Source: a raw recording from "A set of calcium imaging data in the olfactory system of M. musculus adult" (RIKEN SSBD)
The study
The authors use in vivo two-photon GCaMP imaging at several stages of the adult mouse olfactory system, comparing activity during nasal airflow (natural breathing, artificial sniffing or continuous flow) and during odors at several dilutions.

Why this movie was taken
It is one of a series of short scans of the dorsal olfactory bulb, recording ongoing activity in mitral/tufted cell dendrites in glomeruli of an anesthetized mouse. Indicator: GCaMP3. No odor is listed; the airflow condition is not stated and sniff times are unknown. Both panels show the same 509 x 56 µm strip, 0.66 µm per displayed pixel (enlarged 3x). Top, gray: fluorescence, lightly smoothed. Bottom: dF/F against the mean of the whole movie, blurred by 5 µm: black no change, red +12%, yellow +32%, white +60% or more, blue -10%, cyan -20%. There are 120 frames, 0.061 s apart (0.0 to 7.3 s). Colors are relative to the movie's own average, not a resting baseline. Motion, bleaching and detector offset are not corrected. No structure is labeled.

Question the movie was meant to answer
Without a listed odor, does fluorescence in this strip change over time, and if so where and with what timing?

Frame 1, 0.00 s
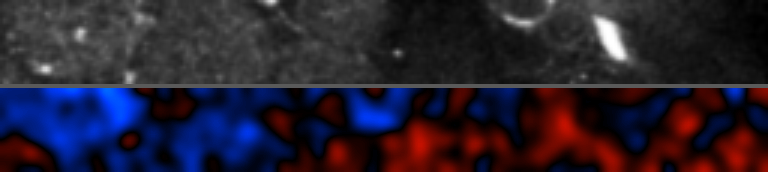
In the olfactory bulb, sensory axons from the nose enter glomeruli and release glutamate onto the apical dendritic tufts of mitral and tufted cells, while periglomerular and short-axon cells restrain that input. Excited dendrites admit calcium through NMDA receptors and voltage-gated channels. GCaMP3 brightens within tens of milliseconds and lets calcium go with a half-time of about 0.13 s at body temperature [PMC4630588], so it blurs but does not erase breathing-rate changes. Other work shows that sensory neurons and mitral/tufted cells lock to breathing without added odor, probably in part because sensory neurons respond to airflow mechanically [PMC7378796]. This scan asks whether these dendrites fluctuate on their own, and whether neighboring glomeruli do so together.

The finely textured, brighter neuropil along about half the strip is probably glomerular dendrite, perhaps more than one glomerulus. The dimmer tissue beyond it holds a very bright elongated body and a curved bright rim, possibly a strongly labeled cell and processes around other cells or a vessel.

At this moment much of the textured neuropil sits roughly 3 to 10% below its movie average, so its dendrites are probably in a relatively low-calcium phase. The dim tissue is patchily above average, which with so few photons may be partly noise. One frame cannot separate a trough between bursts from slow drift.

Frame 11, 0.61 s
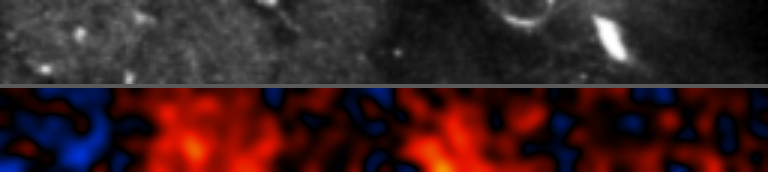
Neighboring patches of dendrite now fluctuate on separate schedules, as expected if each is a glomerulus with its own sensory input. The neuropil at the textured end is about 6% above its average by 0.12 s, 7% below it at 0.31 s, up again by 7 to 10% at 0.43 to 0.49 s and near average by 0.61 s. That rules out slow drift there. The next stretch stays near average until it rises by 8% at 0.61 s, as the first falls. Each patch spans roughly 80 to 90 µm, about the size of a glomerulus, whose median effective diameter in young adult mice is 78 µm [PMC12686850].

A third patch, in the dim tissue before the curved rim, also rises by about 8% at 0.31 s and again at 0.61 s, so this tissue probably includes a weakly labeled glomerulus.

Peaks about 0.3 s apart could follow breathing, with different phases. Swings of this size are slow enough for GCaMP3 to follow, and bright landmarks in the tissue stay put, so dendritic calcium is the simpler reading, although small axial movements cannot be excluded.

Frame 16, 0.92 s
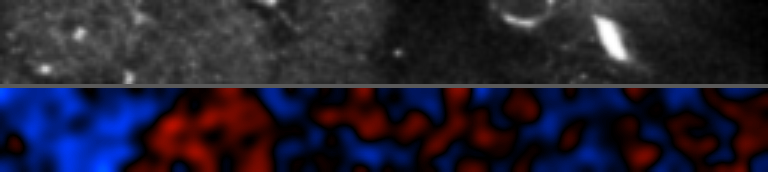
The glomerular patches keep cycling, each with its own timing. The patch at the textured end switches from slightly below to about 8% above its average between 0.67 and 0.74 s, is still raised at 0.80 s and is 5% below by 0.92 s. With earlier peaks near 0.1 and 0.43 s, it repeats every 0.3 to 0.35 s, within the 2 to 4 Hz breathing range of anesthetized rodents [PMC7378796].

The second patch is already high at 0.61 s, peaks about 11% up at 0.67 to 0.74 s and fades gradually, as expected when dendrites clear calcium and GCaMP3 releases it. The patch in dim tissue peaks alongside it but is gone by 0.92 s. Between them, a fourth patch dips, lowest at 0.80 s at about 5% below average, then recovers. Short-axon cells might be inhibiting it, or it may be at a later breathing phase.

The first patch loses its signal in steps of 3 to 7% per frame, which GCaMP3 release can follow. Breathing-linked axial motion is still possible, but the patches' opposite changes rule out uniform brightness change.

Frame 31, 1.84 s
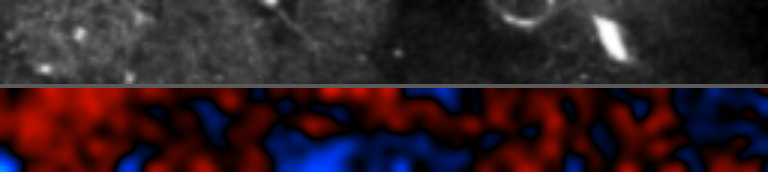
The patch at the textured end keeps a steady rhythm, low at 0.98 s, up at 1.10 s, low at 1.29 to 1.35 s, up at 1.47 s, low at 1.66 to 1.72 s and up again by 1.78 to 1.84 s, so its input probably returns every 0.3 to 0.4 s. These peaks are similar, about 5% above average, with troughs 5 to 8% below. The fourth patch tends to oppose it, mainly in the half farther from the bright neurite end beside it: that half is about 5% up at 1.35 s and again up near 1.6 s, but down at 1.10, 1.47 and 1.84 s. Glomeruli tuned to different breathing phases could alternate this way, and lateral inhibition could sharpen the contrast.

The second patch works more slowly, sinking after its early bout and then rising by 6% at 1.66 s.

A thin neurite between the second and fourth patches behaves differently again. Its bright end gains about 10%, and up to 20% at its brightest point, from 1.23 to 1.41 s, then settles, while the patches on either side do not share the gain. A local calcium rise in that process would explain this. A small focal shift could too, but the landmarks hold still and the gain does not repeat with the fast cycles.

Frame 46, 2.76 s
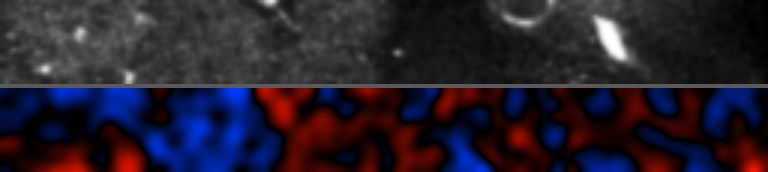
The dendrites of two neighbouring glomerular patches sink together, and then only one recovers, so their inputs probably part again. The second patch is about 3% above average at 1.96 s, 3% below it by 2.27 s and still 4 to 5% low at 2.76 s, probably because its sensory drive lapses and the mitral/tufted tufts clear calcium. The fourth patch is low from 2.33 to 2.52 s but then rises to about 6% above average at 2.70 s and is fading by 2.76 s.

The patch at the textured end keeps its rhythm, peaking at 1.84, 2.15 (about 8% up) and more weakly at 2.45 s (about 2% up), and dropping to 7% below average at 2.70 s, exactly when the fourth patch peaks. Both are low at 2.33 s, so the alternation rides on slower changes in the fourth patch. The first patch's fall of some 10% between 1.84 and 1.96 s is one that GCaMP3 can follow.

The neurite's end again stays raised, by about 10% from 2.33 to 2.64 s, while its visible shaft becomes fainter. A local calcium rise or a slow shift of focus could explain that, but it lasts longer than one of the fast cycles.

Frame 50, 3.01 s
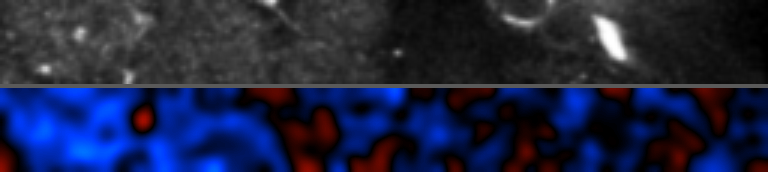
The dendrites in the patch at the textured end go through another cycle while their neighbour stays quiet, so the two glomeruli are probably not sharing one drive. The first patch rises to about 6% above its average by 2.82 s, holds at 2.88 s, is near average by 2.94 s and 7% below it by 3.01 s. This peak follows the one at 2.45 s by nearly 0.4 s, still compatible with breathing. The rise stops sharply at the border with the second patch, which stays 3 to 5% low throughout and so has probably missed at least one cycle of input.

The fourth patch drops from slightly raised at 2.76 s to about 4% low at 2.82 s, just as the first brightens, so the two alternate here. The first patch's fall of about 13% in 0.12 s is steep, but GCaMP3 releases calcium quickly enough to report it if the patch's resting level lies well below its average. A focal shift would have to brighten one patch, dim another and leave the second and the bright spots within the first unchanged, which makes local calcium signals the likelier explanation.

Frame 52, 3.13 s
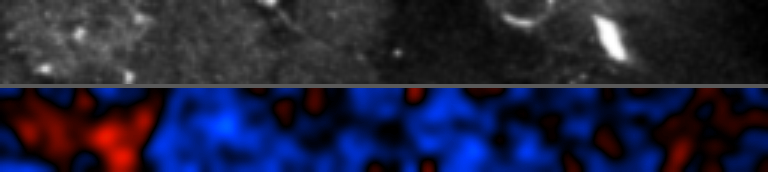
The dendrites in the patch at the textured end begin another cycle, about 0.3 s after their last peak, which is again a plausible breathing rate and slower than a mouse heartbeat. The patch stays about 7% below its average at 3.07 s, then much of it rises to about 3% above by 3.13 s, strongest near its border with the second patch. Synchronous sensory input could start such a rise, since a gain of about 10% in a single frame lies within GCaMP3's speed of binding calcium.

The second patch stays 5 to 7% low throughout and has now missed another cycle. The fourth patch also slips to about 3% low as the first rises, consistent with their opposite timing. The neurite's shaft shows no clear change beyond frame-to-frame noise, so it gives no sign of a rhythmic focal shift. Reduced dendritic calcium remains the better explanation for the second patch's low, though slow drift is possible.

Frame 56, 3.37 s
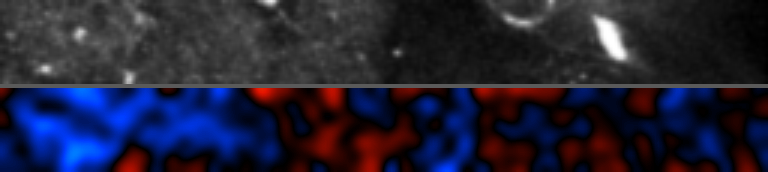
The dendrites in the patch at the textured end finish another cycle and lose their signal in steps, as fading input and calcium clearance would produce. The patch is most evenly raised at 3.19 s, about 4% above average, fragments at 3.25 s, is just below average by 3.31 s and reaches about 6% below at 3.37 s. This fall, spread over nearly 0.2 s, is comfortably within what GCaMP3 can report.

The fourth patch runs opposite again, about 5% low at 3.19 s and modestly above average by 3.31 s, while the second patch stays low and misses the whole cycle. The neurite's shaft hardly changes, so the alternation is not accompanied by a visible change of focus there. A small bright structure at the first patch's border stays raised by 6 to 10% as the patch sinks, perhaps a juxtaglomerular cell or process with its own calcium timing.

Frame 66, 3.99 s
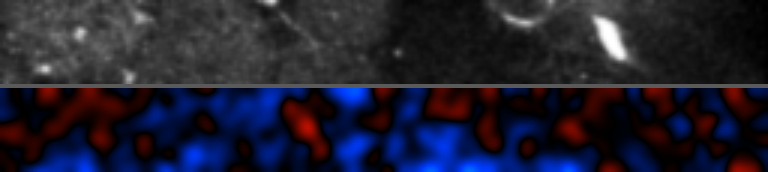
The dendrites in the patch at the textured end complete two more cycles, with the second stronger, so their drive probably varies from breath to breath rather than arriving as a fixed pulse. The patch is about 8% above its average by 3.50 s, still raised at 3.56 s, below average by 3.62 s and 8% below at 3.74 s. It begins recovering at 3.80 s, then brightens throughout to about 11% at 3.86 s and returns near average by 3.99 s.

The neighbouring second patch approaches average around 3.86 s but shows no comparable peak, so the strong cycle remains largely confined to one glomerulus. The half of the fourth patch farther from the neurite's bright end moves the other way, about 7% low at 3.56 s, 4% up at 3.68 s and 7% low again at 3.93 s, so the two probably prefer opposite breathing phases.

The neurite's shaft becomes easier to trace by 3.50 s and stays so through both a trough and a peak of the first patch. Any slow change in focus there therefore does not drive the fast cycles, and local calcium input gains support.

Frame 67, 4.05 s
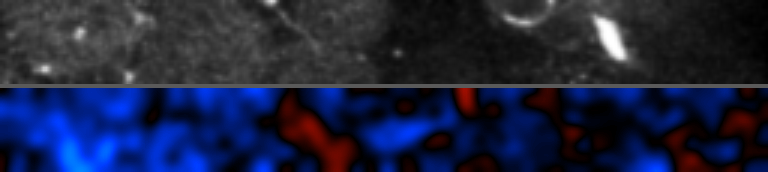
The dendrites in the patch at the textured end finish the strong cycle by dropping into a trough, probably because this pulse of input has ended and calcium is being cleared. At 3.99 s much of the patch still sits near its average. By 4.05 s nearly all of it is below, by 7% overall and 12% or so in its deepest parts. The second patch also remains about 5% below average, so the shared low does not mean that the two glomeruli had the same preceding peak.

From the 3.86 s peak, the first patch loses about 18 percentage points in 0.18 s. GCaMP3, which loses half its bound signal in about 0.13 s at body temperature, can follow that if the patch's calcium-poor level lies well below its average. The neurite's shaft stays traceable, and a band along and beyond it remains modestly above average while the patch sinks, so the fall is local rather than a dimming or defocus of the whole tissue.

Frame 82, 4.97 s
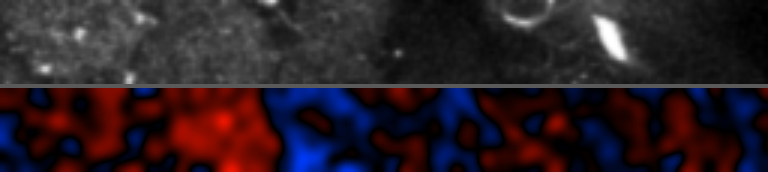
The dendrites of the second patch re-engage after nearly 2 s at or below average, so the drive to this glomerulus probably comes in bouts. The rise starts at 4.17 s in the part next to the first patch and spreads toward the fourth, reaching about 7% above average over the patch by 4.23 s and holding to 4.36 s. The patch returns to average by 4.42 s, then is raised by 5 to 7% from 4.66 to 4.97 s. Its earlier silence therefore was not simply slow drift, and this longer plateau suits sustained calcium entry.

The first patch keeps its own timing, about 4% up at 4.17 and 4.54 s and 6% up at 4.91 s, a cycle of 0.3 to 0.4 s. At 4.78 s it is 9% low overall, up to 16% in places, while the second patch peaks right across their border. Separate inputs or lateral inhibition could do this. The fall of some 12% in 0.12 s is within GCaMP3's reach.

The third patch rises by about 5% at 4.48 to 4.54 s, between the second patch's bouts. The neurite's shaft fades gradually, so focus may be drifting slowly, but the second patch rises and falls within that drift.

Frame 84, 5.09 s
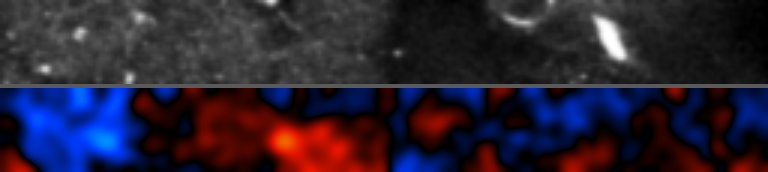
The dendrites of the fourth patch rise just as the first patch falls silent, so their inputs probably reach them at different phases. At 4.97 s the fourth patch sits about 3% low beside a raised second patch. By 5.03 s the rise begins at their border, and by 5.09 s it fills the half of the fourth patch farther from the neurite's bright end, at about 8% above average. The second patch fades only partway, as gradual calcium clearance would allow.

The strongest point, near 20%, lies on a fine process beside that border that has become easier to see at 5.09 s. Calcium entry could brighten it, but so could the process moving into focus. The neurite's own shaft changes little.

The first patch drops from weakly raised to about 6% low over the same 0.12 s, a fall GCaMP3 can report. Opposite calcium changes in two separately driven glomeruli are the simplest reading, with tissue movement possible but not needed for the main swing.

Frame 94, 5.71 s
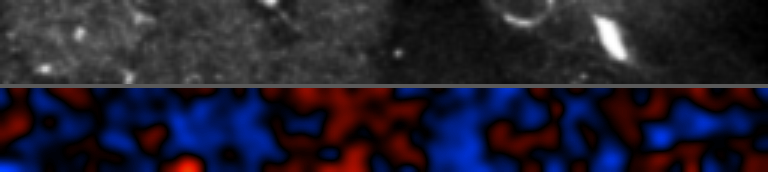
The dendrites in the patch at the textured end go through two more cycles, raised about 7% at 5.21 and 5.28 s, low at 5.46 to 5.52 s, up again by 5 to 7% at 5.58 and 5.64 s and near average by 5.71 s. Peaks about 0.35 s apart keep a plausible breathing rate. The third patch joins only the first peak, so the two glomeruli probably share some cycles of input but not all.

The low at 5.52 s spans most of the strip by a few percent, including weakly labelled tissue, so a small shared brightness change may add to it. By 5.58 s the first patch has gained some 10% in one frame, while the fourth patch splits: the half nearer the neurite's bright end is 7% up and the other half 4% down. The farther half has been the one opposing the first patch, so this territory may hold two sets of dendrites with different inputs, perhaps two glomeruli or a glomerulus and neighbouring processes. Noise could exaggerate the split.

One small spot at the second patch's edge stays raised by 5 to 10% from 5.28 to 5.71 s while nearby dendrites sink, perhaps a juxtaglomerular process with slower calcium.

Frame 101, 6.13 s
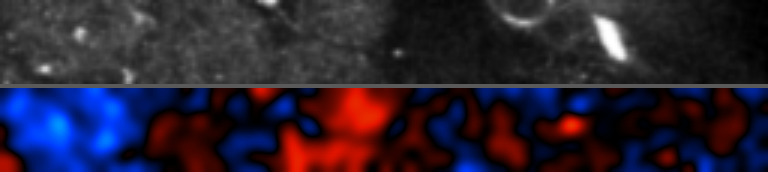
The dendrites of the first and fourth patches now alternate through a full cycle, so the two glomeruli probably receive input at opposite breathing phases. The fourth patch is about 5% above average at 5.77 s, 7% in the half farther from the neurite's bright end, while the first is 5% low. The first then rises to 7 to 9% above by 5.89 to 5.95 s, is still slightly raised at 6.01 s as the fourth drops below average, and falls to 7% below by 6.13 s as the fourth rises to 7% again. Peaks about 0.3 to 0.4 s apart in both patches keep the breathing-like rhythm, half a cycle out of step. Lateral inhibition could sharpen it.

The second patch rises with the first but stays raised by 4 to 5% through 6.07 s and has faded to average by 6.13 s.

The first patch gains about 12 percentage points between 5.83 and 5.89 s, among its quickest rises, and loses about 16 from 5.95 to 6.13 s. Synchronous input and GCaMP3's fast binding and tenth-of-a-second release can account for both. Movement remains possible, but it would have to reverse between neighbours without shifting the bright spots.

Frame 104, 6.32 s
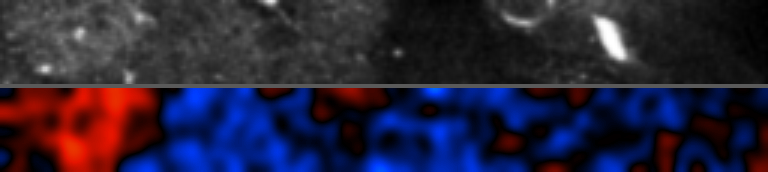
The dendrites of the first and fourth patches trade activity again, probably because their inputs are offset by about half a breathing cycle. The fourth patch is about 8% above its average at 6.20 s and near or below average by 6.32 s. At 6.26 s, when the first has already risen, only the half of the fourth nearer the neurite's bright end is still raised by about 5%, while the half that alternates with the first is back near average. So the overlap belongs to a part of the territory that follows its own timing. The first patch is 8% up at 6.26 s, roughly 0.3 s after its last peak, and holds at 6.32 s. Lateral inhibition may shape this handover.

The second patch sinks to about 5% low as the first rises, so their shared rise in the last cycle was not a stable pairing.

The first patch gains some 11 points between 6.20 and 6.26 s, quick but possible for a GCaMP3 rise. The neurite's shaft shows no matching change. Weakly labelled tissue dims by about 2% at 6.32 s, so any shared brightness change is small beside the patch signals.

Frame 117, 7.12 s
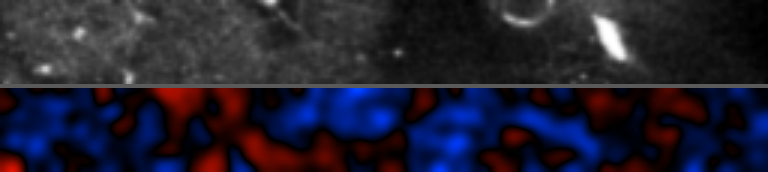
The dendrites of the first and fourth patches hand activity over twice more, then the first and second patches rise together, so the glomeruli probably share some cycles of input and not others. As the first patch drops below average by 6.44 s, the fourth starts to rise at one edge. It is about 9% above average across its width at 6.50 s, when the first is 6% low, and has faded by 6.69 to 6.75 s.

The first patch peaks in between, about 7% up at 6.63 s, sinks to 7% below average at 6.87 s and reaches 10% above by 6.99 s, with the second patch raised 6% beside it and the fourth low. These peaks are about 0.36 s apart, so the first patch has skipped no cycle.

By 7.12 s the first patch is slightly below average while parts of the second stay raised, as gradual calcium clearance would allow. The first patch's fall of 12 points in 0.13 s is within GCaMP3's range. Tissue movement is not fully excluded, but a beat this regular that reverses between neighbours is more likely breathing-linked input.

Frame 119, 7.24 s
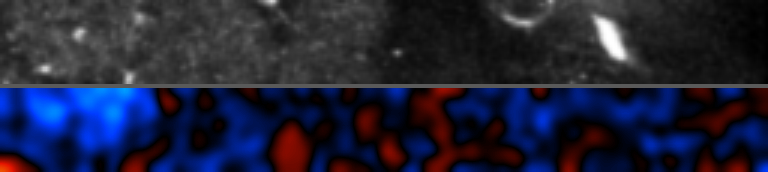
The dendrites in the patch at the textured end sink into another trough, probably because the pulse that peaked at 6.99 s has ended and calcium is being cleared. The patch goes from 2% below average at 7.12 s to about 6% low at 7.18 and 7.24 s, up to 13% low in places. The low stops near the border with the second patch, which settles only to around average, so the fall is local. A small area at the first patch's far edge stays raised, by up to 7%, as it has in several earlier troughs, so it may be the edge of another glomerulus with an opposite phase.

As the first patch falls, part of the fourth beside the second rises about 8% at 7.18 s, then largely fades by 7.24 s. That fits the opposite timing of these two patches, although so brief a local rise may also contain noise. The neurite's shaft changes no more than its usual flicker. Local breathing-linked drive is the likelier cause, and movement is not ruled out.

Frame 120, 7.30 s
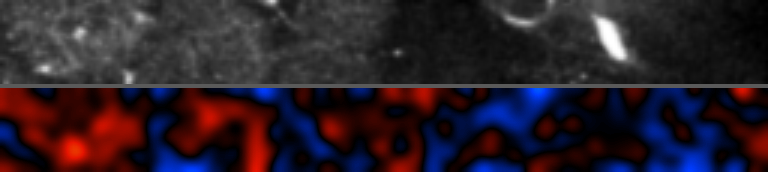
The dendrites in the patch at the textured end start another cycle as the scan ends, about 0.3 s after their 6.99 s peak, so a rhythmic drive at a plausible breathing rate probably continues. Most of the patch goes from about 6% low to about 4% above average, with one spot near 10% or more. The second patch rises only in part, mainly toward the fourth, and stays low beside the first, so their border again separates two signals. The fourth patch is near average and patchy.

A gain of about 10 points in one frame is quick, but GCaMP3 binds calcium fast enough to show it. The neurite's shaft and bright landmarks stay put.

Over the movie, fluorescence fluctuates locally. The first patch beats 2.9 times a second without missing a cycle, half of the fourth beats at the same rate about half a cycle out of step, and the second changes in slower bouts. The beat fades within about 25 µm at the first patch's border, and the bright spots inside it neither shift nor flicker in time with it. Calcium driven by breathing is therefore the best explanation, though without a breathing record it is not proven, and small axial movement cannot be fully excluded.

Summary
Olfactory sensory axons release glutamate onto mitral/tufted dendrites in glomeruli, calcium enters, and GCaMP3 reports it with slight blurring; local interneurons limit the response. Airflow can drive this input without odor: in other work, sensory neurons and mitral/tufted cells lock to breathing at rest, partly through mechanical sensitivity [PMC7378796].

Here, four patches of probable glomerular dendrite fluctuated on partly separate schedules. The first, at the textured end, beat 2.9 times a second throughout, with 21 peaks 0.3 to 0.4 s apart and none skipped. Its peaks ranged from 2 to 11% above average (strongest at 3.86 and 6.99 s) and most troughs were 5 to 9% below. Half of the fourth patch beat at the same rate but about half a cycle out of step, clearest from 5.77 to 6.56 s, on top of slower changes. The second worked in bouts: up 11% near 0.7 s, low from about 2.3 to 4.1 s, then raised from 4.23 to 4.36 s and from 4.66 to 4.97 s. The third, weakly labelled, had a few slow rises and only a faint share of the beat.

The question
Yes, fluorescence changes over time, in local, glomerulus-sized patches. The first patch and half of the fourth follow a regular 2.9 Hz rhythm with nearly opposite phases; the second and third change mainly over a second or more. Uniform brightening or bleaching cannot explain this.

The cause is probably sensory input locked to breathing. The rate lies within the 2 to 4 Hz breathing range of anesthetized rodents [PMC7378796]. GCaMP3's release half-time of about 0.13 s at body temperature [PMC4630588] permits falls of 12 to 18% in 0.12 to 0.18 s if calcium-poor fluorescence lies at least some 15 to 20% below the average. Sideways movement stays under half a micrometre, and bright spots inside the first patch do not flicker with it. Small axial movement is not excluded, and without a breathing record the phase within the sniff cannot be assigned. Two other strips of the series also fluctuate near 2.8 Hz, which suggests a shared driver.

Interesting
1. The first patch and half of the fourth beat at one rate but half a cycle apart. Their glomeruli may prefer different breathing phases, perhaps sharpened by lateral inhibition. Confidence is high in the alternation and moderate in its cause. Record breathing together with a calcium-insensitive red marker, then block nasal airflow or inhibition.

2. The second patch goes quiet for nearly 2 s beside a steadily beating neighbour and shows almost no beat of its own. Its drive may come in bouts, through changing sensory input or local inhibition. Confidence is moderate that the change is real, low on its cause. Repeat longer scans under controlled artificial sniffing, imaging sensory terminals and dendrites together.

3. Small structures keep their own time: a spot at the second patch's edge is raised from 5.28 to 6.07 s while nearby dendrites rise and fall, one at the first patch's border outlasts its fall near 3.3 s, and the neurite's end rises about 10% for 0.2 to 0.4 s near 1.3 and 2.5 s. These could be juxtaglomerular cells or processes with slower calcium, or small focus changes. Confidence is low. Test with higher-magnification volume imaging and interneuron-specific labelling.

